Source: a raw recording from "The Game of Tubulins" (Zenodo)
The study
The review covers the tubulin family, including γ-tubulin. To follow γ-tubulin in living cells, the authors use human U2OS osteosarcoma cells stably coexpressing TUBG shRNA, which lowers endogenous γ-tubulin by about 50%, and shRNA-resistant γ-tubulin (TUBG1) with GFP at its C-terminus.

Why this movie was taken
It is the full-field record of what the authors call the γ-tubulin meshwork; Videos S2 and S3 are crops of it. One field holds two interphase cells, numbered 1 and 2 in yellow in the first and last frames, and parts of neighbours. Grey is γ-tubulin-GFP, the only channel. Coloured marks are drawn-on annotations, not fluorescence: yellow arrowheads, centrosomes; blue (cyan) arrows, γ-strings; magenta arrows, γ-tubules; green arrowheads, "nucleating γ-tubulin foci". A mark appearing or vanishing is not a biological event. Laser-scanning confocal, 300 frames; the paper's figure gives one image every 5 min, so about 24 h 55 min if no frames were omitted. No time stamps or pixel size. No drug or stimulus recorded. Section or projection, and any refocusing or shift of field, are unknown; the video is 8-bit and JPEG-compressed.

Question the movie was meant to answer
How is γ-tubulin distributed in the cytoplasm and nucleus of interphase cells, and does the distribution change over time?

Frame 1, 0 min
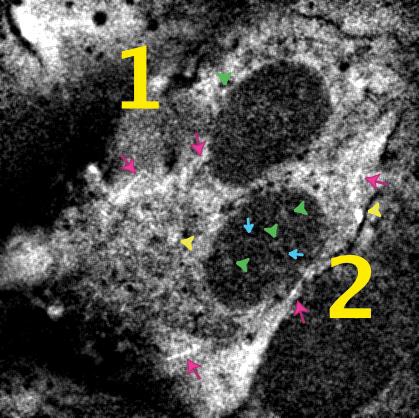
These two U2OS cells are in interphase, with intact, smooth-edged nuclei lying side by side and most of their γ-tubulin-GFP in the cytoplasm. γ-Tubulin is best known from other work as the core of ring complexes that template microtubules at centrosomes, Golgi and other sites; most of it is soluble, and a smaller pool enters the nucleus. The authors propose that it also assembles into strings and tubules forming a meshwork across both compartments. Because the tagged protein stands in for partly depleted endogenous γ-tubulin, the movie can ask where each pool sits and whether it reorganises over about a day.

At the start, the cytoplasm holds a grainy, dense pool, with small round voids that are probably vesicles or droplets excluding the protein. Straight streaks, the annotated γ-tubules, run through it and along the border with a neighbour. One marked centrosome is a compact bright spot near that border; the other, beside a nucleus, barely exceeds its surroundings. The nuclei are dimmer but not empty, and their marked strings and foci are close to the noise. Brightness alone cannot separate polymer from soluble protein or thicker cytoplasm, and microtubules are unlabelled, so nucleation is not shown directly.

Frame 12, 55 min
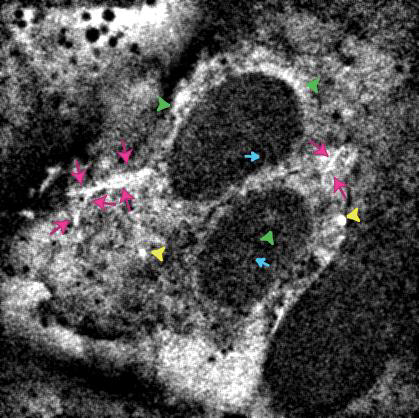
The cells stay in interphase and keep remodelling their cytoplasmic γ-tubulin, while both nuclei remain intact and dim. The clearest change is at the margin left of the nuclei: short streaks give way to a thin, near-continuous line by 20 min, then a curved strand, and by 45–55 min a thick, straight band. At 10–40 min a smooth, pale oval body presses against the upper nucleus here, and the early line runs along its lower edge; the body fades as the band thickens. It may be a dome of a neighbouring cell, which favours a cell contact as the site of the line. γ-Tubulin could still be bundling or being recruited along microtubules there, but a folded or thickened edge would look similar. The band changes shape between frames, so this is not steady elongation of one tubule.

The lower-left cytoplasm also advances into the gap it faced, mostly by 20 min, probably by spreading and carrying its γ-tubulin with it. The rim around the upper nucleus brightens early, then fluctuates.

Both centrosomes persist. The once-faint one is now distinct and lies farther from the lower nucleus; its uneven brightness could reflect focus rather than γ-tubulin recruitment. The marked nuclear strings and foci still cannot be followed above noise.

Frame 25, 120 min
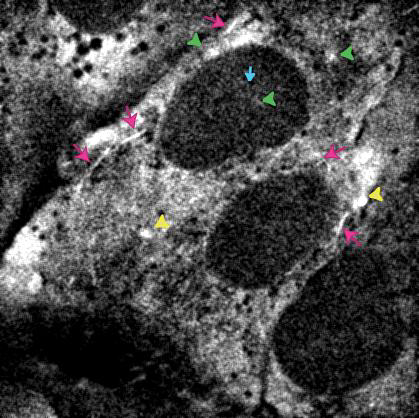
The cells are remodelling their shared edges, and γ-tubulin-GFP follows. The thick band left of the nuclei peaks near 65 min, then gives way by 75 min to a thin, curved line that persists to 120 min. From 90 min a bright lobe, apparently continuous with the upper cell's perinuclear cytoplasm, fills in outside that line. The line therefore probably follows a contact between the two cells or an overlapped edge; a cortical microtubule bundle carrying γ-tubulin could lie along the same path. Meanwhile the lower cytoplasm withdraws or thins, reversing its earlier advance, although a focus shift could contribute.

The upper nucleus moves toward its upper-left neighbour as the gap between them narrows, and the brightest perinuclear γ-tubulin gathers on that side.

Both centrosomes dim around 90 min and partly recover, more like focus changes than loss and reassembly. From 90 min a streak lies beside the border centrosome, but growth from it is not shown. The nuclei stay intact and dim, with no traceable strings.

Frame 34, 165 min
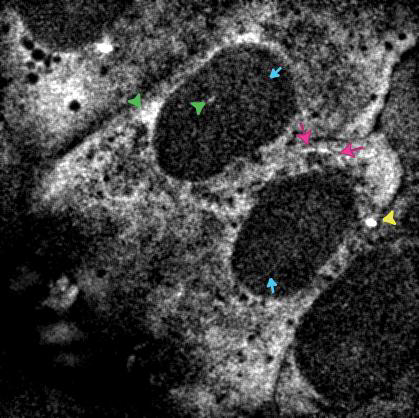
The lower cell abruptly pulls in its left-hand margin, and its contents recoil away from the released edge. From 130 to 140 min γ-tubulin-GFP concentrates in a rounded lobe there, as expected if cytoplasm thickens while adhesion weakens. Within one frame, at 145 min, the lobe has become a compact bright ball beside an open dark gap, and by 150 min only scattered patches remain. Between 140 and 155 min the lower nucleus shifts away from this side by about a fifth of its own width and the right-hand neighbour's nucleus follows slightly, while the upper nucleus hardly moves. Such unequal displacement fits release of a tensed, adherent edge better than a focus change or a moved field. Actomyosin contraction is the usual driver; in other cells, partial loss of adhesion itself triggers actomyosin-dependent rounding (PMC10165398).

The curved line left of the nuclei breaks into short streaks by 135–140 min and is lost with the margin, supporting its dependence on the cell contact. The upper cell's lobe remains as a void-rich wedge. From 150 min an arc-like streak lies between the nuclei.

The border centrosome sharpens into a compact spot as its flanking streaks fade, while the other is lost after 135 min and returns only as a faint patch at 155 min, perhaps out of plane. A similar unmarked spot, probably another centrosome, appears near the upper-left neighbour's nucleus. One marked focus in the upper nucleus barely exceeds noise at 160–165 min.

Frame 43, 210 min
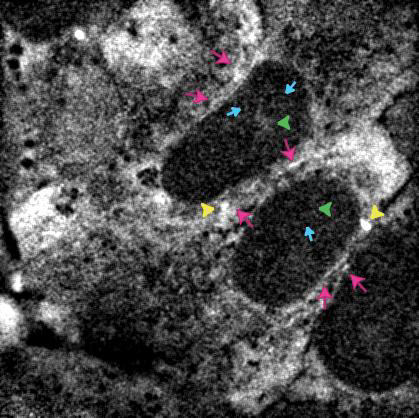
The cells are closing the gaps around them, and the upper nucleus changes shape with its surroundings. γ-Tubulin-rich cytoplasm refills much of the lower-left gap gradually, from 170 to 210 min. An abrupt loss followed by slow recovery fits retraction and re-spreading better than a lost and regained focus. The cleft between the upper cell and its upper-left neighbour narrows by 180 min and is largely closed by 190 min, probably by spreading or overlap. Over the same period, the upper nucleus shifts toward the lower one and becomes narrower, with a straighter flank, as if squeezed, though a different optical slice could contribute. A rounded, void-containing cytoplasmic body appears beside it from 180 min, perhaps a protrusion entering the plane.

The arc between the nuclei lengthens and straightens by 190 min, then weakens. Paired streaks beside the border centrosome are clear at 200–210 min; these could be γ-tubulin along microtubules or two apposed cell edges. The missing centrosome returns at 170–180 min, then blurs, supporting movement through focus. Nuclear strings remain untraceable.

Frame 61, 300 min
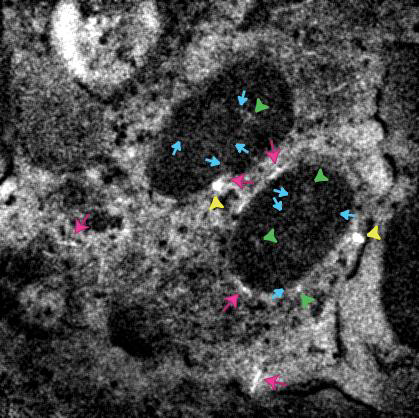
The cells are easing apart on their right-hand border, and the crowded γ-tubulin there spreads out. The right-hand neighbour's nucleus withdraws steadily through the interval, leaving broader cytoplasm and, by 285–300 min, dark clefts near the border centrosome. The paired streaks beside it are already one by 220 min and fade by about 285 min. This suggests dependence on close cell packing or edge contact, though loss of an aligned microtubule scaffold would look similar.

Between the nuclei, γ-tubulin-GFP forms a strong band around 255–270 min, then breaks into separate streaks. The left centrosome resolves from about 230 min into a compact spot against the upper nucleus, which is itself broader again, as if less squeezed.

In the left cytoplasm, short streaks appear from 220 min with changing orientations, suggesting brief assemblies or filaments crossing the plane. The nearby bright wedge fades after 270 min. In the upper-left neighbour's region, a rounded body grows and gains a bright rim, perhaps a domed or rounded cell. A faint focus holds one place inside the upper nucleus, suggesting a real local γ-tubulin pool or a fold of the envelope; strings remain untraceable.

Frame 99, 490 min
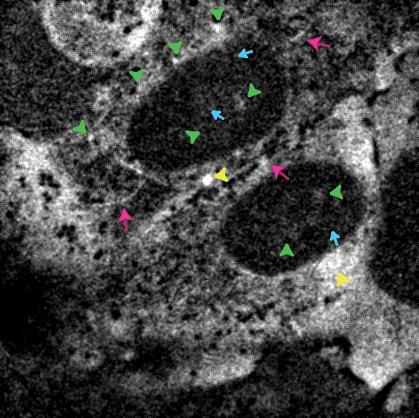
The lower cell and its right-hand neighbour close the cleft between them, reversing the earlier separation, and the lower nucleus turns by roughly 25° with its surroundings. The cleft shortens by 365 min, carries a straight γ-tubulin streak at 395 min and is no longer clear by 425 min. Its centrosome stays compact while shifting along the nuclear flank, dims at 425 min, and by 490 min only a diffuse bright patch lies near its mark. Displacement out of focus is likelier than disassembly, but a single channel cannot exclude dispersal. From 425 min, the lower margin also draws back, opening a broad gap.

The other centrosome remains a compact spot against the upper nucleus. By 490 min long streaks run past it between the nuclei, consistent with γ-tubulin along aligned microtubules or apposed cell edges; outgrowth from the centrosome is not shown. Void-rich cytoplasm brightens again at the left.

A focus keeps the same place within the upper nucleus throughout these three hours, moving with it. This persistence makes noise unlikely and favours a stable local γ-tubulin pool, although an invagination of the envelope, common in cultured cells, could look the same. Strings remain untraceable.

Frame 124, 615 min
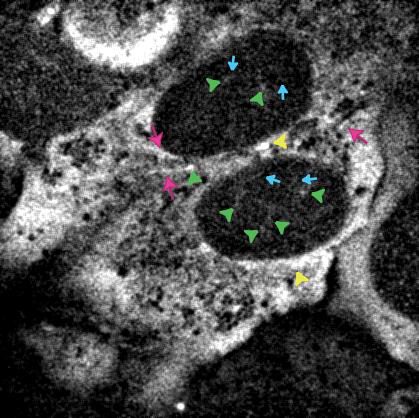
The lower cell and its right-hand neighbour part again, undoing the closure seen by 490 min. A narrow cleft opens by 550 min and widens to 615 min as the lower cell's corner draws in. Its γ-tubulin-rich cytoplasm brightens beneath the nucleus, as expected if retraction makes it thicker, so new assembly need not be involved. Actomyosin tension is the probable driver.

This cell's centrosome reappears as a compact spot under the nucleus at 550–580 min, then is lost again, which favours movement through focus over dispersal.

The two nuclei slide past each other and crowd together, and the other centrosome ends up between them, still against the upper nucleus. It looks elongated from about 565 min, perhaps two centrioles, though unresolved. A thin streak pointing toward it from the left lasts from 530 to about 590 min, then shortens as the nuclei close in. It could be γ-tubulin along microtubules or a cell contact.

Inside the lower nucleus a focus holds one position through this interval, as another does in the upper nucleus, so both are probably lasting local pools or envelope folds. No string can be followed.

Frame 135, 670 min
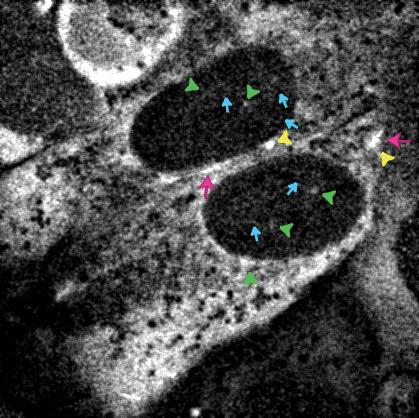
The lower cell is polarising along one diagonal axis, and its γ-tubulin-rich cytoplasm is redistributed to match. Its corner beneath the nucleus smooths away between 625 and 650 min, leaving a long, taut edge, while the cytoplasm at the opposite end fills out into a broad bright arm by 670 min. Voids within the arm spread into loose rows along the same axis, probably vesicles or droplets carried by cytoplasmic flow or ordered by microtubules. The edge's smoothness suggests actomyosin tension. A short bright strip at the left margin appears by 635 min and fades by 670 min, more like a transient fold than a lasting tubule.

The nuclei now lie nearly parallel, and γ-tubulin streaks between them align with this axis, as expected along microtubules or cell borders. The centrosome there alternates between a round spot (640–650 min) and an elongated one (635, 655 min), as two close centrioles turning in and out of the plane would. The second centrosome's mark jumps to the far nuclear flank, without a clear spot to track. The rounded upper-left body shows a fuller ring with a brighter interior, perhaps another slice through a dome. Nuclear strings remain untraceable.

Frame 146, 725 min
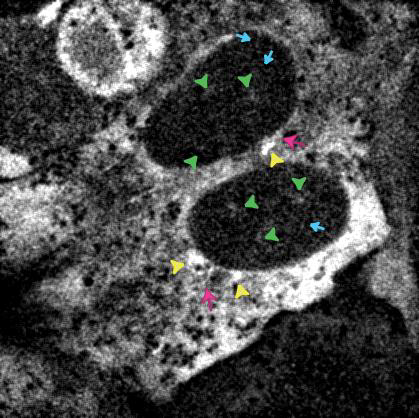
The lower cell stops extending along its diagonal axis and draws back. Its far arm blunts into a bright lobe by 705-715 min, then shrinks to a dimmer, tapered end by 725 min. Meanwhile, from about 690 min, γ-tubulin-rich cytoplasm builds into a thick, angular band around the opposite flank of the nucleus, and the once taut edge becomes scalloped. Actomyosin contraction could shift and thicken cytoplasm in this way; thicker cytoplasm carries more γ-tubulin-GFP per pixel, so no new assembly is required. Voids cluster as their rows break up.

The streaks between the nuclei fade as the upper nucleus tilts away, again tying them to cell packing or aligned microtubules. The centrosome there elongates from 715 min, possibly two centrioles or an adjoining γ-tubule. The lower cell's centrosome mark keeps jumping; two bright patches are marked at 725 min, but neither can be traced back.

The upper-left body now shows a dim oval within void-rich cytoplasm, suggesting a rounded, possibly engulfed, cell with a nucleus rather than just a dome. No nuclear string is traceable.

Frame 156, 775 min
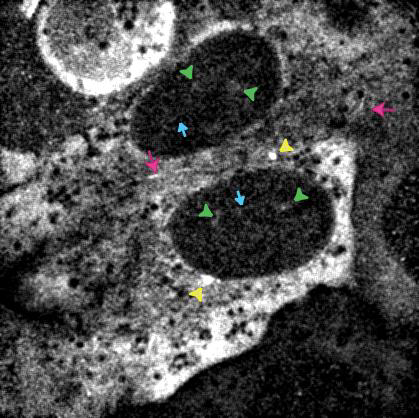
The lower cell reshapes into an angular outline and re-extends the arm it had just withdrawn. Its γ-tubulin-rich cytoplasm reaches past the nucleus on the upper-right side as a small point at 740 min, a sharp spike at 750 min and a straight-sided corner by 765-775 min. A taut edge between corners is typical of adhesion points under actomyosin tension. The opposite arm fills out again from 740 min, and its voids line up along the margin by 760-765 min before loosening. Flow or thickening could account for the brightness without new assembly.

The centrosome between the nuclei is compact at 740 min, elongated at 750-765 min and compact again by 770 min, still fitting two close centrioles turning through the plane. As the upper nucleus withdraws, this spot ends nearer the lower nucleus, so its assignment to the upper cell is uncertain. Thin γ-tubulin streaks enter the internuclear strip at 740-765 min, then only a short piece stands out. A bright patch under the lower nucleus at 775 min may be the second centrosome.

The rounded body enlarges and its inner oval loses its boundary, weakening the earlier nucleus reading. Nuclear strings remain untraceable.

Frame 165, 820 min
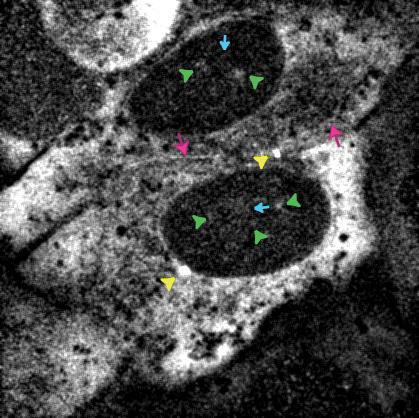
The cells pull their edges apart while both centrosomes become easier to follow. The compact spot beneath the lower nucleus stays against the nuclear envelope throughout and shifts slightly along it, so the uncertain patch at 775 min now looks like that cell's centrosome. The centrosome between the nuclei resolves into two spots at 810 min, then one dominates at 820 min. This revives the two-centriole reading, with one perhaps tilting out of plane; duplication is not shown.

A thin γ-tubulin streak extends through the internuclear strip by 790 min and persists in changing form, consistent with aligned microtubules or a cell border.

From 800 min, straight clefts sharpen at the left, and by 820 min another lies along the upper cell's right edge. The lower arm shortens into a void-rich lobe as the opposite corner broadens, probably under actomyosin tension. Small foci recur in both nuclei, one sharp at 805 min in the upper, but strings remain untraceable.

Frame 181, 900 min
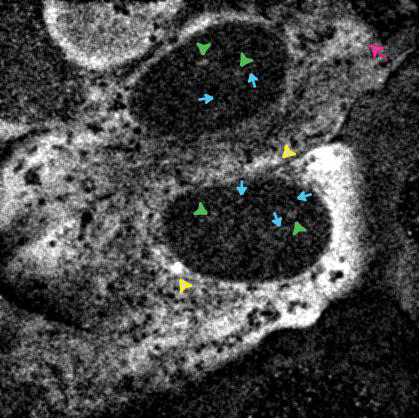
The lower cell smooths its angular outline and redistributes its γ-tubulin-rich cytoplasm around the nucleus. The void-rich lower lobe flattens after 845 min into a long band along the free edge, a small bulge forms there by 900 min, and the upper-right corner rounds off. Changing adhesion and actomyosin tension could drive this without new γ-tubulin assembly.

In the lower nucleus, a faint focus still holds the position it has occupied for several hours, is clear until about 865 min and is lost by 900 min. Two foci also keep fixed places in the upper nucleus. Such persistence rules against noise and favours real local γ-tubulin pools, although envelope folds are possible and nucleation is not shown. Strings still cannot be followed.

The centrosome between the nuclei shifts toward the lower cell's corner, appears as two spots at 850 and 860 min, and is lost in a diffuse streak by 900 min, probably out of focus. The other stays at the nuclear envelope. The internuclear γ-tubulin streak persists to about 890 min and then disappears, as the left-hand clefts close or leave the plane and the upper cell's right edge draws in.

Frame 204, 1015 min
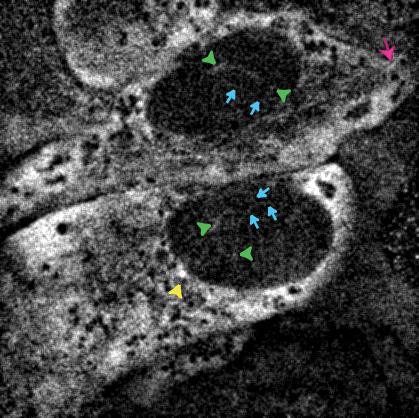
The two cells settle along a straighter shared boundary, and the lower cell shifts cytoplasm away from its right flank. γ-Tubulin-rich cytoplasm there swells into a thick crescent by 920 min, becomes angular by 960 min and thins to a narrow rim by 1015 min. The void-rich lower margin turns ragged from 940 min and draws in, leaving a dim fringe, while the left cytoplasm brightens. Flow under actomyosin tension could move this pool without new assembly.

The upper cell extends a tapered arm to the right by 960 min. From 975 min a dark cleft separates the cells at the left, reaching toward the nuclei by 1015 min. The internuclear γ-tubulin streak returns at 920-960 min, so its earlier loss was temporary.

The internuclear centrosome reappears as a compact spot at 995–1005 min, then fades again, supporting movement through focus. The other stays at the nuclear envelope but dims. One focus in the upper nucleus is brighter than before and keeps its place, and another does so in the left part of the lower nucleus; both are probably lasting pools or envelope folds. Strings remain untraceable.

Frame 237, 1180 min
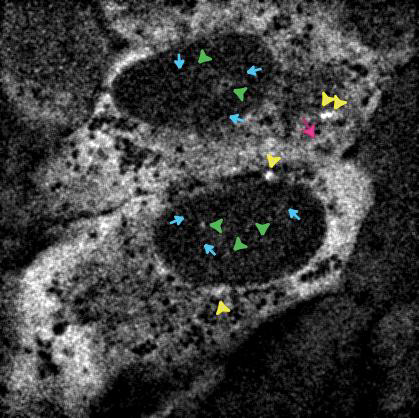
Both cells now show more than one centrosomal spot, and those of the lower cell travel along its nuclear envelope. A new spot emerges at the lower nucleus's facing edge at about 1105 min and slides leftward along the envelope to 1180 min. This cell's older spot beneath the nucleus, compact at 1110–1115 min and intermittently later, moves the opposite way, so the two circle the nucleus in the same sense. They are probably two separated centrosomes, as after duplication, but a centriole marker would be needed. In this cell line centrosomes move along γ-tubules and around the nuclear envelope, and lowering TUBG1 reduces that motion (PMC10488117).

The upper cell's spot is compact at 1040 min, double at 1085–1105 min, mostly single at 1110–1135 min and double again at 1140–1150 and 1180 min. A centriole pair turning through the plane would do this; duplication is not shown. Because this pair and the lower cell's spot are seen together, earlier notes may have merged two cells' centrosomes into one internuclear spot.

The upper cell withdraws its left arm after 1125 min into a void-rich fan beside the nucleus, and the rounded neighbouring body leaves the plane. The lower cell's left edge draws in while γ-tubulin-rich cytoplasm thickens along it and the right flank; redistribution could explain this.

A focus in the upper nucleus is brightest from about 1070 to 1125 min and persists more dimly, supporting a real local γ-tubulin pool, though an envelope fold remains possible. Strings remain untraceable.

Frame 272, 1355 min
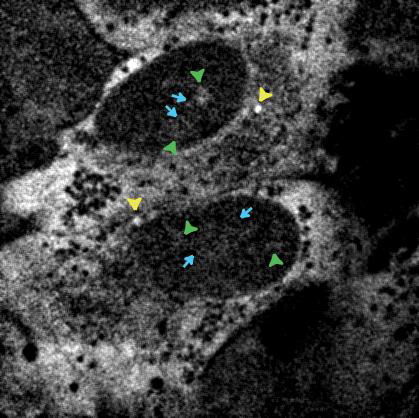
The right-hand border suddenly gives way, and both cells recoil from it. Up to 1350 min the upper cell's right flank is a smooth, bright lobe. In the single step to 1355 min the neighbour's cytoplasm beyond it is replaced by a dark gap, the flank turns ragged and dim, and the lower cell's right rim dims too. The lower nucleus jumps away from the gap by about a quarter of its length and the upper one by about a tenth, while neighbours on other sides stay put. Neither refocusing nor a moved field would displace cells so unequally, so a tensed adhesion probably ruptured; actomyosin is the likely source of the tension.

Before this, the lower cell's centrosome slides along the nuclear envelope, covering nearly half the length of the nucleus by 1310 min. It then fades and is found again, dim, at the nucleus's left end by 1355 min. Dynein pulling on microtubules is a likely mover, and a γ-tubulin track could contribute. The spot beneath that nucleus is compact at 1210 min, then lost. The upper cell's pair draws in toward its nuclear envelope and alternates between single and double, as expected if two centrioles or centrosomes rotate through the plane.

The upper cell re-extends its left arm by 1240 min. γ-Tubulin streaks persist along the shared border until about 1295 min. Foci keep their places in both nuclei; strings remain untraceable.

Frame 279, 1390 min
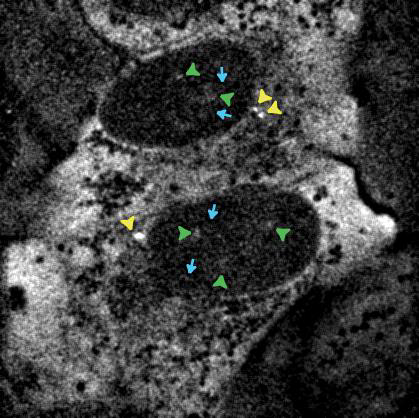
The two cells recover from the rupture of their right-hand border and rebuild those margins, as the neighbour refills the gap. The dark gap shrinks over about 20 min. From 1375 min the lower nucleus moves partly back toward the right, as if pulled by the newly spread edge. The lower cell pushes out a dim point by 1370 min that is a bright, sharp corner by 1380 min, while the upper cell's ragged flank becomes a smooth lobe; a narrow dark cleft now separates both from the neighbour's dim cytoplasm. Actin-driven spreading probably carries soluble γ-tubulin along. This gradual refilling with nuclear return supports real retraction and re-spreading, although refocusing may sharpen some edges.

The upper cell's centrosome broadens, elongates and resolves into two spots by 1390 min, again fitting two centrioles or centrosomes turning in the plane. The lower cell's brightens by 1365 min and stays at the nucleus's left end, so its dimming was temporary.

A thin γ-tubule beside the upper nucleus is clear only at 1365 min, as a brief assembly or a filament crossing the plane would be. Foci keep their positions in both nuclei, including the lower nucleus's left part; strings remain untraceable.

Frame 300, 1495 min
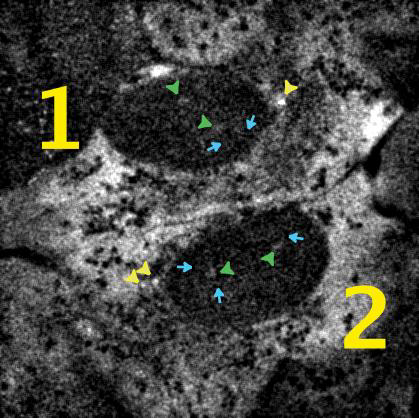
The two cells end the movie still in interphase, with intact nuclei and no division in nearly 25 h, while their edges continue to remodel. The lower cell's sharp corner blunts by 1410-1425 min and spreads into a broader, dimmer margin after 1440 min. The upper cell rounds out a bright lobe opposite it, which is angular by 1495 min. Adhesion and actomyosin probably drive this, carrying γ-tubulin-rich cytoplasm along.

From 1440 min long γ-tubulin streaks return between the nuclei. By 1495 min one runs into the cleft separating the cells on the right, favouring a cell border, although microtubules may align there too.

The upper centrosome's two spots merge into one from 1410 min, with a brief hint of two around 1470–1480 min. The lower cell's spot stays single until two appear at 1495 min. Paired centrioles turning through focus would fit; duplication is not shown.

Foci remain at fixed positions in both nuclei to the end, supporting stable local γ-tubulin pools or envelope folds, but nuclear strings remain untraceable.

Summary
Γ-Tubulin-GFP reports a mostly cytoplasmic pool, with bright centrosomal spots, transient streaks and a dimmer nuclear signal. In other work, γ-tubulin ring complexes template microtubules; microtubules are unlabelled here, so nucleation is not shown. Both cells stayed in interphase for nearly 25 h, their nuclei intact but shifting, turning and changing shape.

The cytoplasmic pool followed cell shape. The lower cell lost its left margin abruptly at 145-150 min, its nucleus recoiling, and refilled the gap by 210 min. It formed a long diagonal edge at 650-670 min and gathered bright cytoplasm around its nucleus by 725 min. At 1355 min the right-hand border gave way in one step: the lower nucleus jumped by a quarter of its length, neighbours elsewhere stayed put, and the margins re-spread by 1390 min. Released tension in adherent edges is the likely cause, probably from actomyosin. Thicker cytoplasm carries more γ-tubulin per pixel.

Streaks came and went, often along cell borders or between the nuclei (210, 490, 920-960, 1495 min). Centrosomes moved along the nuclei and dropped in and out of view. From 1105 to about 1310 min a lower-cell spot travelled along the nuclear envelope to the left end.

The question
The movie answers partly. It clearly shows γ-tubulin-GFP concentrated in the cytoplasm throughout and at centrosomes whenever they are in view. Nuclear signal stayed near 0.3 of the surrounding cytoplasm (uncorrected for background), so no net shift between compartments is evident. The cytoplasmic distribution clearly changes: compare 0, 725, 1015 and 1495 min. How much of this is assembly rather than flow, cell thickness or focus is not established.

Inside the nucleus, foci are faint but lasting. One upper-nucleus focus keeps its place relative to the nucleus in most of the movie from about 150 min to the end; others hold for hours, such as the lower-nucleus focus from about 480 to 890 min. These are local pools or envelope folds, not noise. Nuclear strings could not be followed, so neither their dynamics nor a continuous cytoplasm-to-nucleus meshwork is demonstrated.

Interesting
1. Streaks accompany cell contacts: the left line breaks up as the margin is lost (135-150 min), and one streak enters a cleft at 1495 min. This could mean γ-tubulin on microtubules aligned with borders, or merely overlapped membranes. Confidence is moderate for the association, low for the cause. Test: membrane and microtubule labels in z-stacks, with soluble GFP as control, then nocodazole.

2. The lower cell shows two centrosomal spots at opposite sides of its nucleus (1105-1210 min), circling it in the same sense, while the upper cell's spot repeatedly splits into two (810, 850, 1085-1105, 1140, 1390 min). The close upper pair may simply be two centrioles, as centrin shows in this line (PMC10488117). The wide lower pair could be separated, duplicated centrosomes, yet no mitosis follows by 1495 min. Confidence is moderate for the spots, low for duplication. Test: centrin and PCNA reporters, z-stacks and longer imaging.

3. Nuclear foci stay fixed for hours while centrosomes move round the envelope. They could be chromatin-bound γ-tubulin, reported with PCNA in S-phase U2OS nuclei (PMC8219688), or envelope invaginations. Confidence is high for persistence, low for identity. Test: lamin, DNA and PCNA labels in z-stacks.

4. A rounded body beside the upper nucleus shows a bright rim and inner oval at 725 min. It could be a domed neighbour, a rounded cell or an engulfed one. Confidence in engulfment is low; the oval later lost its boundary. Test: membrane, DNA and LAMP1 labels in three dimensions.

